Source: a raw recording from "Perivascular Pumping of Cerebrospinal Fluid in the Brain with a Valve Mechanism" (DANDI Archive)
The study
The authors use two-photon microscopy in living mice to image penetrating branches of the middle cerebral artery at two depths (0 and 100 µm), with air puffs to the whiskers. They ask how arterial wall motion could act on cerebrospinal fluid in the spaces around these vessels.

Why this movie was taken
It is one of many recordings in the collection, not chosen for what it shows, and may be uneventful. It is recording 3 of mouse 314 (female C57BL/6JRj, 87 days old), at depth 0 µm, the upper plane. FITC dye in the blood makes vessel lumens bright, so their width reports vessel diameter; the wall and the fluid around it are not labelled. The single grayscale panel shows the penetrating artery in cross-section (the round profile near the centre) with other vessels around it. Protocol timing: baseline 0 to 30 s, whisker air puffs 30 to 60 s, no stimulus 60 to 89 s. Each of the 178 frames averages 57 raw frames (about 0.5 s), so heartbeat pulsation is not resolved. Contrast is fixed; motion and bleaching are uncorrected. Comb-like edges are a scan artefact. The scale is not recorded, and the picture may be rotated or mirrored.

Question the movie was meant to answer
Does the diameter of the artery change during or after whisker stimulation, and if so, when and how?

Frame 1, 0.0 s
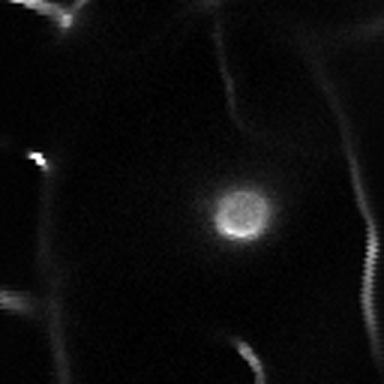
The penetrating artery is carrying blood from the middle cerebral artery's surface network down into the cortex, and at this moment it is at rest, before any whisker puff. Its FITC-filled lumen is an open, nearly circular profile, as expected of a pressurised vessel crossing the plane steeply. Plasma carries the dye while red cells exclude it, so the brighter crescent along one side is probably a plasma-rich layer near the wall, although a tilted vessel could also produce it. Thinner vessels nearby run partly in the plane and fade where they leave it; without labels or flow direction, I cannot sort them into arterioles, capillaries and venules.

Unlabelled smooth muscle rings the artery, and its partial contraction (tone) sets the diameter. In other work, whisker input excites barrel cortex, and neurons, astrocytes and endothelium signal the muscle to relax, widening arterioles within a second or two. The puffs from 30 to 60 s test whether that happens here. A widening wall would push on the surrounding perivascular fluid, which is why its motion matters, but this movie can report only the lumen. One frame gives a reference width, and cannot show whether the resting tone is steady or already fluctuating, as slow vasomotion often makes it.

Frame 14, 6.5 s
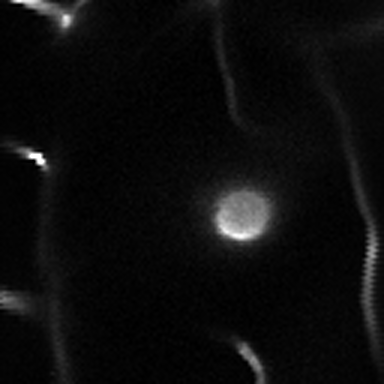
The artery holds its resting tone through these first seconds: its lumen keeps the same width and round outline to within frame-to-frame flicker, so its smooth muscle shows no net contraction or relaxation. This gives a steady short baseline, though slow vasomotion, typically near 0.1 Hz in other work, needs longer to exclude.

The change is in a thin side vessel far from the artery. Its short segment, brighter than the arterial lumen, shortens slightly and stays compact until 5.5 s; by 6.5 s dye signal reaches further along the adjoining, previously dim stretch. Such brightness suggests plasma with few red cells, which would otherwise exclude dye. Red cells probably packed the dim stretch and then gave way to plasma, as happens when capillary flow is uneven or briefly stalls. A small depth shift could also bring that stretch into focus, since some thin vessels change slightly in brightness too. Neither explanation requires a change in the artery.

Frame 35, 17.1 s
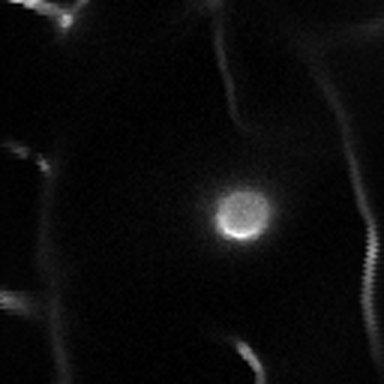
The artery is still holding its resting tone: its lumen keeps the same width to within about 1% through 17 s. That is long enough for more than one cycle near 0.1 Hz, so any vasomotion here is at most about half a percent in amplitude.

Blood in the thin side vessel is switching irregularly between cell-poor plasma and red-cell-rich stretches. Its dye signal is a long streak from 6.0 to 9.6 s, contracts to a spot at the bend at 10.1 s, spreads back along the adjoining limb by 11.1 s, and returns to a compact, dimming spot until 13.6 s. By 14.6 to 15.1 s only the limb is bright; the bend refills at 15.6 to 16.6 s and both are dim at 17.1 s. Most states last only half a second to two seconds, so brief groups of red cells passing through fit better than one long stall, although plasma may pause between groups. Other vessels do not brighten or dim with it, which argues against a focus shift. With no puff yet and a steady artery, this looks like local, spontaneous flow.

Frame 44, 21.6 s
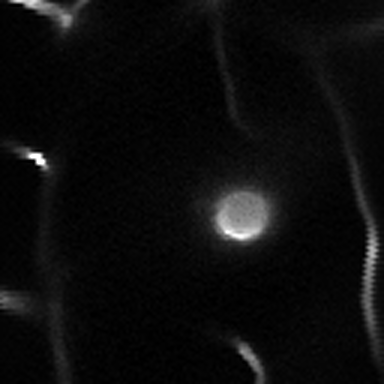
The artery still holds its resting tone, with no visible change in lumen width or outline, so its smooth muscle has shown no spontaneous dilation or constriction this late in the baseline.

The thin side vessel refills with cell-poor plasma. By 17.6 to 18.1 s dye has brightened in the limb leading to the bend while the bend itself is dark; by 18.6 to 19.1 s the bright column reaches round the bend, closing the earlier gap. The bend dims again at 19.6 to 20.1 s while dye stays in the limb, then column and bend are both bright by 21.6 s, brighter than the arterial lumen, as expected where few red cells displace dyed plasma. Red cells probably left the gap within about a second, and a second, thinner group then passed. The front's advance hints at flow from limb to bend, but half-second sampling cannot establish direction. With the artery unchanged, local red-cell distribution or resistance is the likelier cause than arterial dilation.

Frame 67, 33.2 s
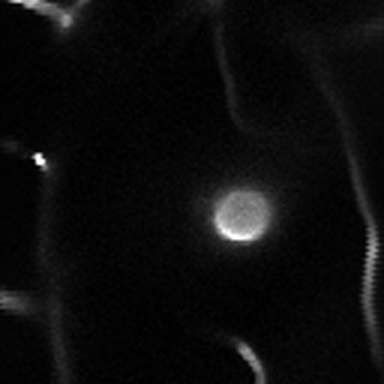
The penetrating artery is starting to dilate. Its lumen holds its resting width, to within about 1%, through the end of baseline and until about 32 s, then widens by roughly 2% at 32.7 s and 4% at 33.2 s, along both axes. Its smooth muscle is giving up some tone, probably in response to vasodilator signals from whisker-driven cortex. An onset two to three seconds into the puffs, after a steady baseline, fits functional hyperaemia in other work. So far the gain is small, and only later frames can show whether it grows; an arousal response to puff onset would start at about the same time.

In the side vessel, dye leaves the limb by 22.6 s while the bend stays bright. From 25.7 s, before any puff, the bright column shrinks at the bend as a little dye returns to the limb, and at 30.2 s the bend dims to less than half before filling again by 31.2 s. Red cells probably passed in small groups. The main changes precede the arterial widening, so they look spontaneous.

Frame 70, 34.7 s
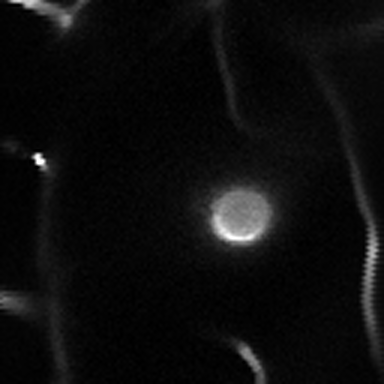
The penetrating artery is dilating quickly. Over 1.5 s its lumen widens from about 4% to about 10% above rest, most of it within the first second, and the gain slows by 34.7 s as the dilation nears a peak. Both axes grow, so the profile stays near-circular, as when a pressurised tube's muscle gives up tone. The wall moves further on one side than on the other, perhaps because surrounding tissue holds it unequally. Neighbouring vessels keep their place and focus, so a depth shift is an unlikely explanation.

The onset, two to three seconds into the puffs after a steady baseline, fits neurovascular coupling. Probably, active cortex and endothelium are signalling the muscle to lower calcium and relax; in awake mice given 30 s of whisker puffs, smooth-muscle calcium fell about 2.5 s into the stimulus and dilation peaked within 5 s (PMC9780254). An arousal response to the puffs could look the same. The outward wall movement should press on the unlabelled perivascular space.

The side vessel's plasma stays compact at its bend, so this early dilation brings no visible change in its cell distribution.

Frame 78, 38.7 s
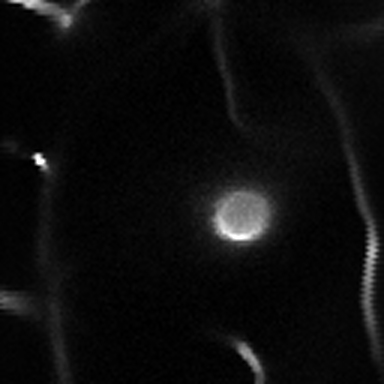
The penetrating artery is regaining tone while the puffs continue. Its lumen is widest at about 34.7 s, then narrows smoothly, passing half of its gain near 37.5 s and still about 3% above rest at 38.7 s, much as wide as when dilation was first visible. The narrowing is slower than the widening, slows as it goes, and has not stopped. So far this is a brief dilation without a sustained plateau. The smooth muscle is probably contracting again as the vasodilator drive fades, perhaps because the cortex adapts to repeated puffs. A waning arousal response to puff onset, or a spontaneous fluctuation, could also look like this.

The lumen edge retreats most on the side where it had advanced most, so the wall is retracing its outward movement. Neighbouring vessels do not change focus in step with it.

The side vessel's plasma stays at its bend, with no clear response to the narrowing.

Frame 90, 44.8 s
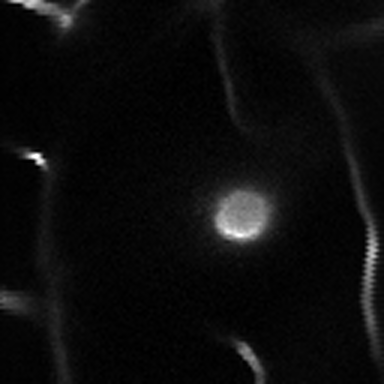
The penetrating artery finishes regaining its tone even though the puffs continue. Its lumen narrows gradually from about 3% above rest at 38.7 s to its resting width by about 43 s, then stays there through 44.8 s. The first dilation therefore takes about two seconds to build and some eight to recover, and leaves no sustained plateau under continued stimulation. Vasodilator drive has probably faded as the cortex adapts, letting the muscle return to its resting contraction, although a waning arousal response would look the same. In other work, 30 s of puffs usually kept penetrating arterioles dilated (PMC9780254), so this full return is not the commonest pattern.

In the side vessel, plasma stays compact at the bend until 40.7 s. Dye spreads into the adjoining limb at 41.3 s as the bend dims to about half, the column is compact again from 42.3 to 44.3 s, then re-extends by 44.8 s. Red cells probably enter and leave in irregular groups. Similar switching occurred before the puffs, so local red-cell traffic remains the likelier cause.

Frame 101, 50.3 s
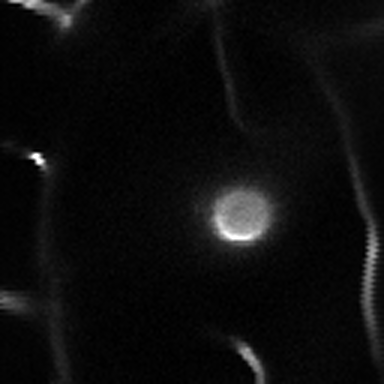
The penetrating artery is dilating again, about 19 s into the puffs. Its lumen stays at resting width until 48.8 s, begins to widen at 49.3 s, and by 50.3 s is about 8% above rest, a rise as fast as the first. It stays near-circular, with most of the wall movement again on the same side. The muscle has relaxed a second time, so simple adaptation to the puffs cannot be the whole story. Two waves can occur during long stimulation: with 30 s of whisker puffs in awake mice, smooth-muscle calcium dropped at about 2.5 s and again between 20 and 30 s, the later wave needing astrocyte calcium (PMC9780254). There, however, the arterioles did not return to rest in between. An arousal or whisking episode, or slow vasomotion, is equally possible; onsets some 17 s apart would be slow for typical vasomotion, and two cannot establish a rhythm.

The side vessel's plasma column retreats to the bend, partly re-extends near 47.8 to 48.3 s, and is compact again by 50.3 s. This repeats its irregular red-cell traffic and began before the artery widened.

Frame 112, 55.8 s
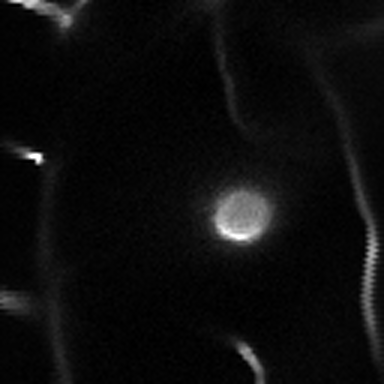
The penetrating artery completes its second dilation and gives most of it back while the puffs are still on. Its lumen reaches about 10% above rest from 50.8 to 51.8 s, nearly the same size as the first peak, then narrows steadily to about 5% by 54.8 s and 3% by 55.8 s. The smooth muscle is contracting again on a similar time course to the first episode, the time above half-peak being about 4.7 s against 4.1 s. Such similar shapes suggest that the vessel wall relaxes and recovers in much the same way each time, and that the second drive was also brief. Renewed cortical drive, arousal, whisking or a slow spontaneous fluctuation could supply it; this interval cannot separate them.

In the side vessel, bright plasma moves off the bend into the adjoining limb by 51.3 s. At 52.3 s the bend and the limb next to it dim sharply, then the bend is bright again at 53.3 s. Red cells probably swept through, diluting the averaged dye signal. Plasma extends into the limb again by 54.3 to 54.8 s. These switches are much faster than the artery's, so local cell traffic remains the likelier cause.

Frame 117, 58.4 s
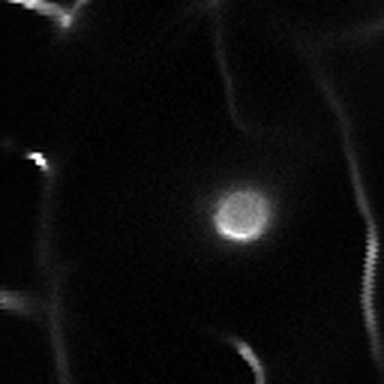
The penetrating artery finishes returning to its resting tone before the puffs end. Its lumen narrows from about 3% above rest at 55.8 s to its resting width by about 58 s, staying round throughout. The second dilation is therefore over, and the smooth muscle is back near its pre-puff contraction, while stimulation is still running. The end of the puffs cannot have caused this recovery.

In the side vessel, the cell-poor plasma shifts as a unit. Between 55.8 and 56.8 s its trailing end leaves the limb while its leading end passes the bend toward the long, dim vessel beyond, then the column holds nearly still to 58.4 s. Both ends moving together suggests red cells pushing in behind the plasma, and hints again at flow through the limb toward the bend. The pause could be a brief stall, or plasma flowing past a steady cell boundary. The artery shows no matching step.

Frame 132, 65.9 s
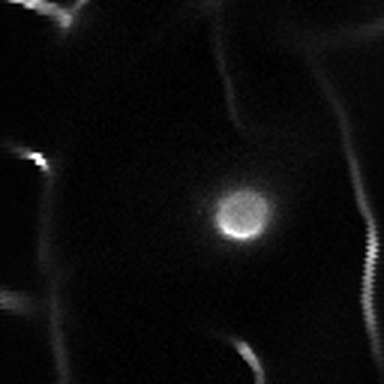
The penetrating artery passes the end of the puffs without an abrupt change in tone. Its lumen, already back at resting width by 58.4 s, keeps narrowing slowly to about 2% below rest by 62 to 65 s, staying near-circular. The step is small but just outside the range seen in the baseline, so the smooth muscle probably contracts slightly beyond its resting tone. A brief undershoot after whisker stimulation is known for cortical blood volume, and constrictor peptide from inhibitory neurons has been proposed as its cause (PMC11785022). Here the drift begins before 60 s, so it may belong to recovery from the second dilation and need not be set off by stimulus offset. There is no rebound dilation.

In the side vessel, dye returns to the limb by 58.9 s, one second before the puffs end, and remains there in varying amounts through 65.9 s while the bend stays bright. The limb is dimmer than the bend, probably because plasma and red cells alternate there within each averaged frame. This refilling supports intermittent cell traffic over a lasting blockage.

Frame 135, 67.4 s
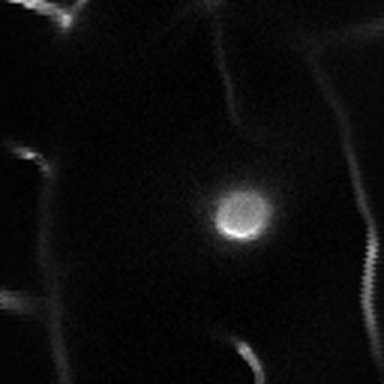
The penetrating artery holds its tone about seven seconds after the last puff. Its lumen stays round at 1 to 2% below its pre-puff width and changes by no more than flicker, so the slow narrowing of the previous seconds does not continue here.

In the side vessel, blood cells probably replace the cell-poor plasma at the bend. The bend stays bright through 66.4 s, dims to half by 66.9 s, and by 67.4 s has lost most of its signal, while dye remains in the limb. Faint dye outlines the darkened bend, as plasma squeezed between dye-excluding cells and the wall might, but the detail is too close to the resolution limit to read cell shape. For so deep a loss to survive half-second averaging, the cells probably moved slowly, paused, or came as a dense group. A leukocyte is possible, but slow red cells would look similar. Neighbouring vessels stay in focus, so a depth shift would not readily explain a loss confined to the bend.

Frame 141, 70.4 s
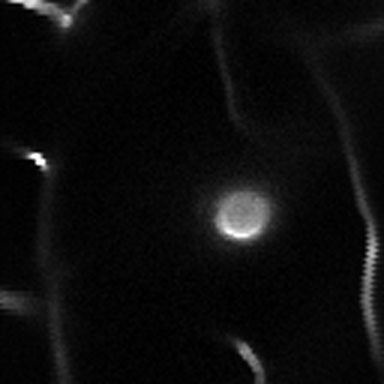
The penetrating artery holds its tone through 70.4 s, about ten seconds after the last puff. Its lumen stays round and about 2% below its pre-puff width, to within flicker, so the muscle shows neither a rebound dilation nor further clear narrowing.

In the side vessel, plasma quickly replaces the cells at the bend. The darkened bend brightens at 67.9 s as the limb dims; by 68.4 s bright plasma fills it. Plasma from the limb probably moved into the bend with red cells following behind it, which again hints at flow from limb to bend, though half-second sampling cannot prove it. Clearance within about half a second makes the lodged leukocyte I allowed for less likely than a short group of passing cells. The bend dims at 69.4 to 69.9 s without losing its shape, then brightens again, probably as some red cells mix into the plasma and pass. The nearly steady artery again points to local cell traffic.

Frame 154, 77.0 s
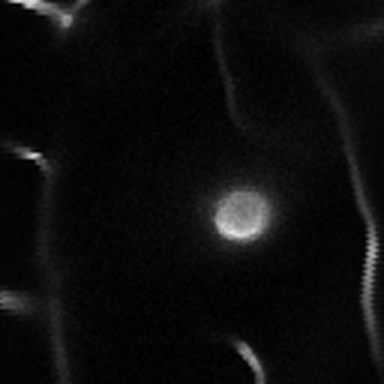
The penetrating artery slowly returns to its resting tone 10 to 17 s after the last puff. Its lumen widens by about 2%, from slightly below its pre-puff width at 70.4 s to that width by 76 to 77 s. The gradual rise ends at rest, so the muscle is probably losing its slight extra contraction, and this is not a new dilation. The bright crescent at the wall looks softer at 77.0 s, perhaps from a small depth or tilt shift, or from red cells thinning the plasma layer.

In the side vessel, a group of red cells probably passes from the limb into the bend. Plasma fills both for most of 71.4 to 75.0 s; by 76.0 s the limb is dark while the bend stays bright, and by 77.0 s the limb has refilled with dye as the bend dims. The order, limb first and bend second, again favours flow toward the bend, though separate groups of cells could give the same sequence. The artery makes no matching change.

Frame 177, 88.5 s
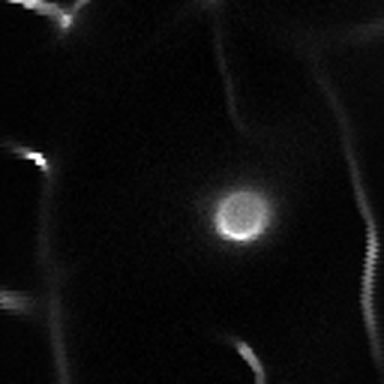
The penetrating artery ends the recording without a new dilation comparable to the two during the puffs. Its lumen stays at resting width to 85 s, widens by only 1 to 2% from about 86 to 87.5 s, and is within 1% of rest by 88.5 s. The wall-side crescent is crisp again by 78.0 s, so its softening was brief and says nothing lasting about tone.

Over the whole trial, the smooth muscle relaxed twice during the puffs, each time by about 10% in diameter: from about 32.5 s, peaking near 34.7 s and back at rest by 43 s, and from about 49.3 s, peaking near 51 s and back by 58 s. A slight constriction of about 2% followed after the puffs and faded by 76 s. Neurovascular coupling could explain the first episode, but the second has no obvious stimulus trigger, and one trial cannot separate coupling from arousal or spontaneous fluctuation.

In the side vessel, plasma refills the bend by 79.0 s and still fills it at 88.5 s, while dye in the limb retreats by 85.0 s and is back by 87.0 s. Red-cell traffic therefore remains uneven beside a nearly steady artery.

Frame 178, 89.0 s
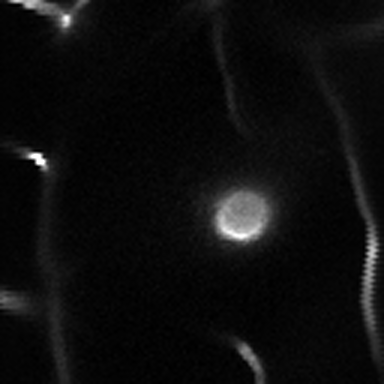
The penetrating artery shows no change in tone in this last half second. Its lumen stays near-circular and within 1% of its resting width, so this is not a third dilation. The wall-side crescent softens slightly without any widening, and a small shift in depth or tilt, or a slightly different red-cell distribution, explains it more simply than muscle relaxation.

In the side vessel, bright plasma stays at the bend with the same outline, while the limb just behind it dims by about a third, perhaps as a few more red cells enter. No vessel need regulate such traffic: at branches of cortical capillaries, red cells divide unequally and in alternation, so flow and cell content fluctuate passively (PMC6750893).

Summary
The penetrating artery carries blood from the brain surface into the cortex, and tone in its unlabelled smooth muscle sets the lumen width that the plasma dye reports. In other work, whisker input makes cortical neurons, astrocytes and endothelium signal this muscle to relax.

Here the artery held steady tone, within about 1%, through the 30 s baseline. It began to widen at about 32.5 s, peaked about 10% above rest near 34.7 s, and narrowed gradually to its resting width by about 43 s while the puffs continued. It widened again from about 49.3 s to a similar peak near 51 s and was back at rest by 58 s, before the puffs ended. It then narrowed slightly further, to about 2% below rest at 62 to 65 s, returned to rest by about 76 s, and ended there.

A thin side vessel meanwhile carried uneven blood throughout: bright, cell-poor plasma and darker stretches, probably rich in red cells, alternated at its bend and adjoining limb, without consistent timing to the artery or puffs.

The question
Yes, the artery's diameter changed during stimulation: two brief dilations of about 10%, each rising within about two seconds and recovering over some seven or eight, with no plateau between them. After the puffs it made only a slight, slow narrowing of about 2%, already under way at 60 s, and recovered.

The first dilation probably is a response to the puffs. It starts two to three seconds after their onset, and three of four other recordings in this collection, including two from other mice, show a clear widening at the same time; a second recording of this artery at this depth shows only a weak one. It could still be an arousal response to the puffs. The cause of the second remains open: the other mice show no comparable late dilation, while this mouse's other recordings show late peaks near 53 s (same plane, weak) and 61 s (deeper plane). Neighbouring vessels do not lose focus or shift enough to mimic either dilation.

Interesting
1. The artery dilated twice under continued puffs and returned fully to rest in between. A late, astrocyte-dependent wave is known in 30 s whisker stimulation (PMC9780254), but there dilation was sustained; arousal, whisking or slow vasomotion could equally explain the second. I am confident of both widenings and unsure of the second's cause. Many trials and puff-free controls, with pupil, whisker, neuronal and astrocyte calcium recording, would test it.

2. The side vessel's plasma shifted between bend and limb before, during and after the puffs, often within half a second, and cells probably replaced it briefly at 67.4 s. Unequal sharing of red cells at branches could do this passively (PMC6750893). I am confident of the switching, less so of its cause or the flow direction. Fast line scans with labelled red cells and leukocytes would show flow, direction and stalls.

3. The artery's lumen edge moved further on one side than the other in both dilations, and its bright crescent kept to one part of the rim. Uneven support from the surrounding tissue, a tilted vessel or an uneven cell-poor layer could contribute. I am sure of both asymmetries, but not what they mean. Depth stacks, labelled red cells and a labelled perivascular space would separate these.

